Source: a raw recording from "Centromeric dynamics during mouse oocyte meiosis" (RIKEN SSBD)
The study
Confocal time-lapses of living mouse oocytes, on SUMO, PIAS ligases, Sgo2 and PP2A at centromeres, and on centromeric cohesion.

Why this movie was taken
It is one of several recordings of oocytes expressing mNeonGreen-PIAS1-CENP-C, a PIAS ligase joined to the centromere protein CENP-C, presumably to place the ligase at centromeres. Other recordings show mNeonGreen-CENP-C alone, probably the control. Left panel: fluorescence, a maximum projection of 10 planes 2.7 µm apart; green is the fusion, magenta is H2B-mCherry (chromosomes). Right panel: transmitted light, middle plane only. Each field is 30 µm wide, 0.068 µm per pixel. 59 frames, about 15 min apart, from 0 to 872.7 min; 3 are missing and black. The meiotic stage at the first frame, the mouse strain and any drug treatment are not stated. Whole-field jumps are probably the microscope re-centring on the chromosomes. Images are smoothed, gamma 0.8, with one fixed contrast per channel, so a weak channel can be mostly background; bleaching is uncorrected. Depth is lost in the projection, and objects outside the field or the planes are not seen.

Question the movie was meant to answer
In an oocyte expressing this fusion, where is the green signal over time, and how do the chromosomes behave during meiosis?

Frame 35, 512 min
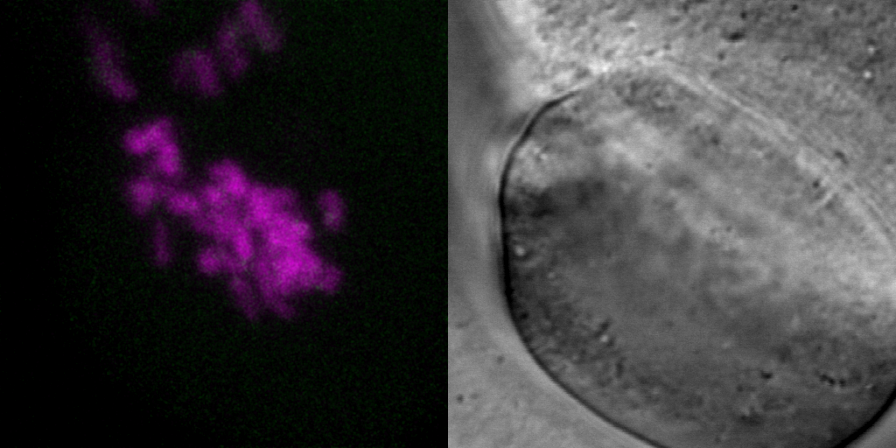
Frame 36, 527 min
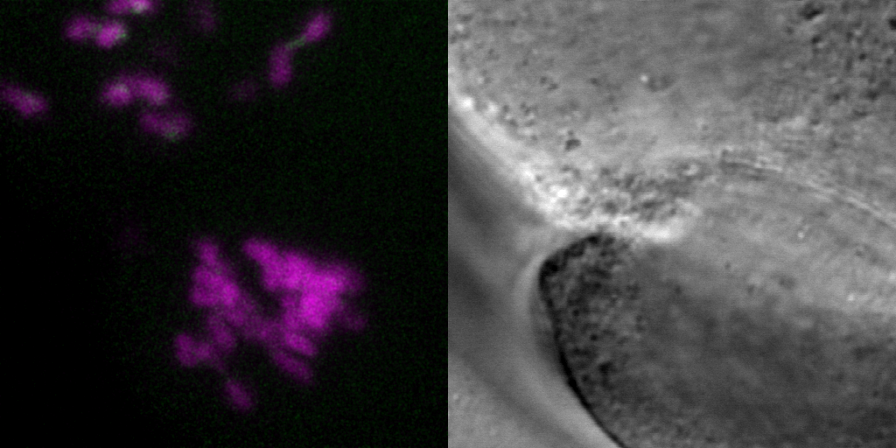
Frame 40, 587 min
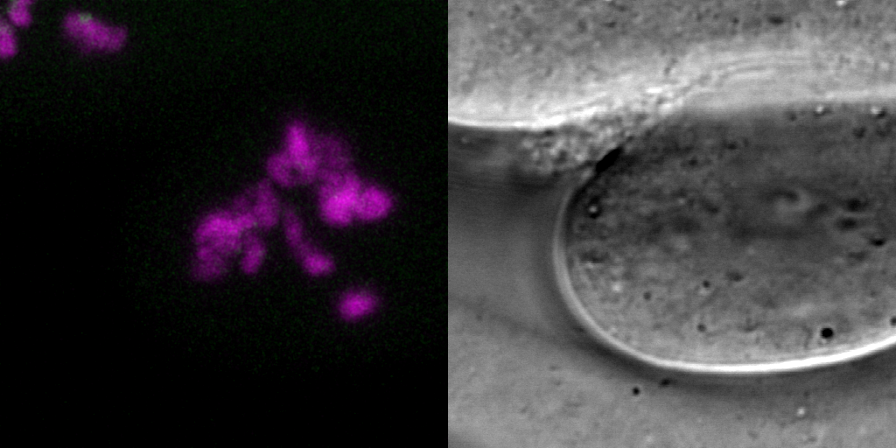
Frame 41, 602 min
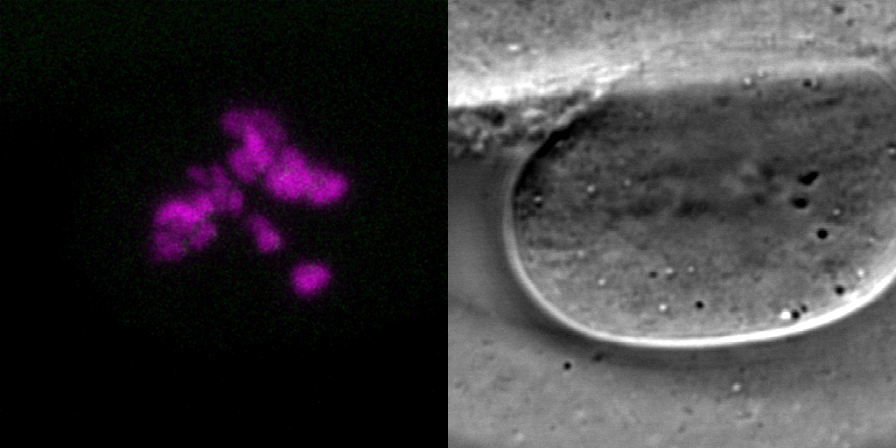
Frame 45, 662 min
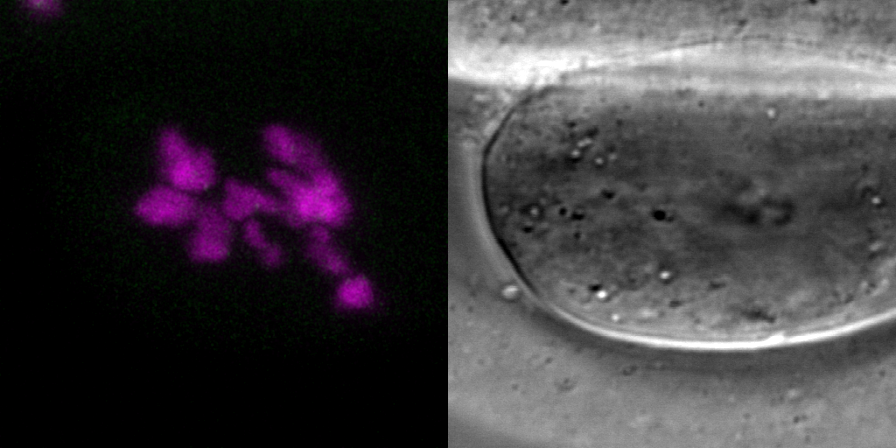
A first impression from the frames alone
Polar body chromosomes carry almost no fusion although their H2B is bright. Seen: from 497 min the polar body's chromosomes have at most faint recurring fusion specks, while oocyte chromosomes in the same frames show foci, clearly at 527 min. The polar body keeps a diffuse haze in the fusion channel until 782 min. Inference: if that haze is fusion protein, the polar body has the protein but its centromeres no longer hold it, suggesting loss of binding rather than lack of supply. Autofluorescence or scattering in the polar body could mimic this. My earlier comparison found similar foci in both sets in one CENP-C-only oocyte.

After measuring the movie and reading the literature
Polar body chromosomes lose the PIAS1–CENP-C fusion first
In three of three mouse oocytes where the two cells could be told apart, an engineered centromere protein carrying a SUMO ligase became several times weaker on the chromosomes of the small discarded polar body than on those kept in the egg, whereas the single usable oocyte with the centromere protein alone showed no such gap; the cause is untested.

What cannot be tested comes first: nothing here measures total fusion protein, SUMO, synthesis or degradation in either cell, and only one oocyte expressing CENP-C alone is usable. Cause and mechanism are therefore inference.

At the first meiotic division a mouse oocyte keeps one chromosome set and places the other in a small polar body. The first reader saw that polar body chromosomes carry almost no PIAS1-CENP-C fusion although their histone label is bright. The pixels confirm this. In the main movie the fusion-to-histone ratio in the polar body is about a quarter of the oocyte's (median 0.26, 22 frames). Isolated chromosomes matched for brightness and sharpness differ twofold in focus strength. Faint foci remain, near the noise limit. One frame, 35, shows equal absolute green, with a poorly placed oocyte set.

The gap is present in 3 of 3 assignable oocytes; L5 gives 0.34 and L6 0.18. In L5 the sets are nearly equal just after separation (0.25 and 0.33). The polar body then falls to 0.04 within about an hour and the oocyte to 0.05 over about four hours. In the one usable CENP-C-only oocyte both sets keep foci for four hours and the ratio is 1.15. That oocyte does show a mild gap at telophase, at the field edge, and a second control is nominally asymmetric but out of focus. In L25, whose cells cannot be assigned, the visible set loses nearly all fusion. Dependence on the ligase is suggestive only.

Could the display produce it? These are maximum projections with planes 2.7 µm apart, and polar body sets are often less sharp. Matched chromosomes and the control argue against this, but raw planes are needed. Bleaching is unlikely: the polar body set was already weak when it entered the field at frame 34.

The reading that protein is present but no longer bound goes too far. The cytoplasm was equally hazy before nuclear breakdown, so the haze may be background. I favour faster turnover of the fusion, with the polar body clearing it sooner or renewing it less. The nearest known result is that human PIAS1 is an RNF4 target; displacement of CENP-C without loss of protein after SENP6 depletion is the main rival. What may be new is the egg versus polar body difference, for an engineered protein, in three oocytes. The source paper was not found. Next: more CENP-C-only oocytes followed past division, a ligase-dead fusion, and proteasome or translation blocks after anaphase.

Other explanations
Active release rather than destruction or shortage (about 20%): for, SENP6 loss removes CENP-C from human centromeres without lowering its total level (PMC6981222). Against, haze is not shown to be fusion, and PB haze is only 0.33-0.58 of the oocyte's in the PIAS movies against 0.93 in L18.
General polar body decline (about 12%): for, late granular PB in the main movie. Against, in L5 the loss is complete by frames 33-34 while PB texture is smooth; L18 lacks it, though followed only about four hours.
Depth, focus, crowding or projection (about 10%): for, PB sharpness is often lower (L5 frame 34: 0.064 vs 0.098), the L6 PB is dimmer (red ratio 0.73) and away from the middle plane, and L5 has only 5 isolated PB chromosomes. Against, in MAIN and L5 PB H2B is brighter (1.30, 1.22), brightness- and sharpness-matched isolated chromosomes still differ in both, and L18 uses the same projection without the gap. Raw planes needed to exclude it.
Bleaching as cause of the difference (about 3%): against, in main frames 30-33 the set assigned to the oocyte was the one in the field, yet the PB set was already weak at frame 34.
mCherry bleed-through may supply the late PB floor (0.017), not the difference.

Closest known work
Nearest opened: PMC5703878, RNF4 ubiquitylates SUMOylated PIAS1 for the proteasome. Same: SUMO-linked PIAS1 turnover. Differs: human cells, no centromere fusion, no polar body.
PMC6981222 (opened): SENP6 loss hyper-SUMOylates CENP-C and displaces it from centromeres without lowering its level. Differs: human somatic cells, no asymmetry between daughters.
PMC6726658 (not opened; abstract): SENP6 and inner kinetochore assembly.
PMC9337984 (not opened; abstract): nascent proteins in the second polar body; no centromeres.
PMC6063951 (not opened; abstract): centromere asymmetry and meiotic drive between homologues before division.
Left as new: only the difference between egg and first polar body for this engineered fusion, in 3 oocytes.

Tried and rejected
Haze as proof of free fusion: rejected, cytoplasm is as bright at the GV stage. L25 as replicate: rejected, cells not assignable; at frame 27 one set reads 0.06 and the other 0.00, and its single visible set reads about 0.00-0.01 by frames 30-37, which speaks against any lasting retention in eggs generally. L2 as second control: rejected, its second set is dim and defocused (red 24 vs 104) though nominally asymmetric (g/r 0.25 vs 0.61), so it neither supports nor excludes the effect with CENP-C alone. L5 after frame 45 and L6 after 37: excluded, boundary lost or sets overlapping. L18 frames 43-44 left out of the median (edge of field) but reported as counter-evidence. Absolute green not compared between movies, since contrast is set per movie. Output of a check was cut and the missing part re-run in a check.

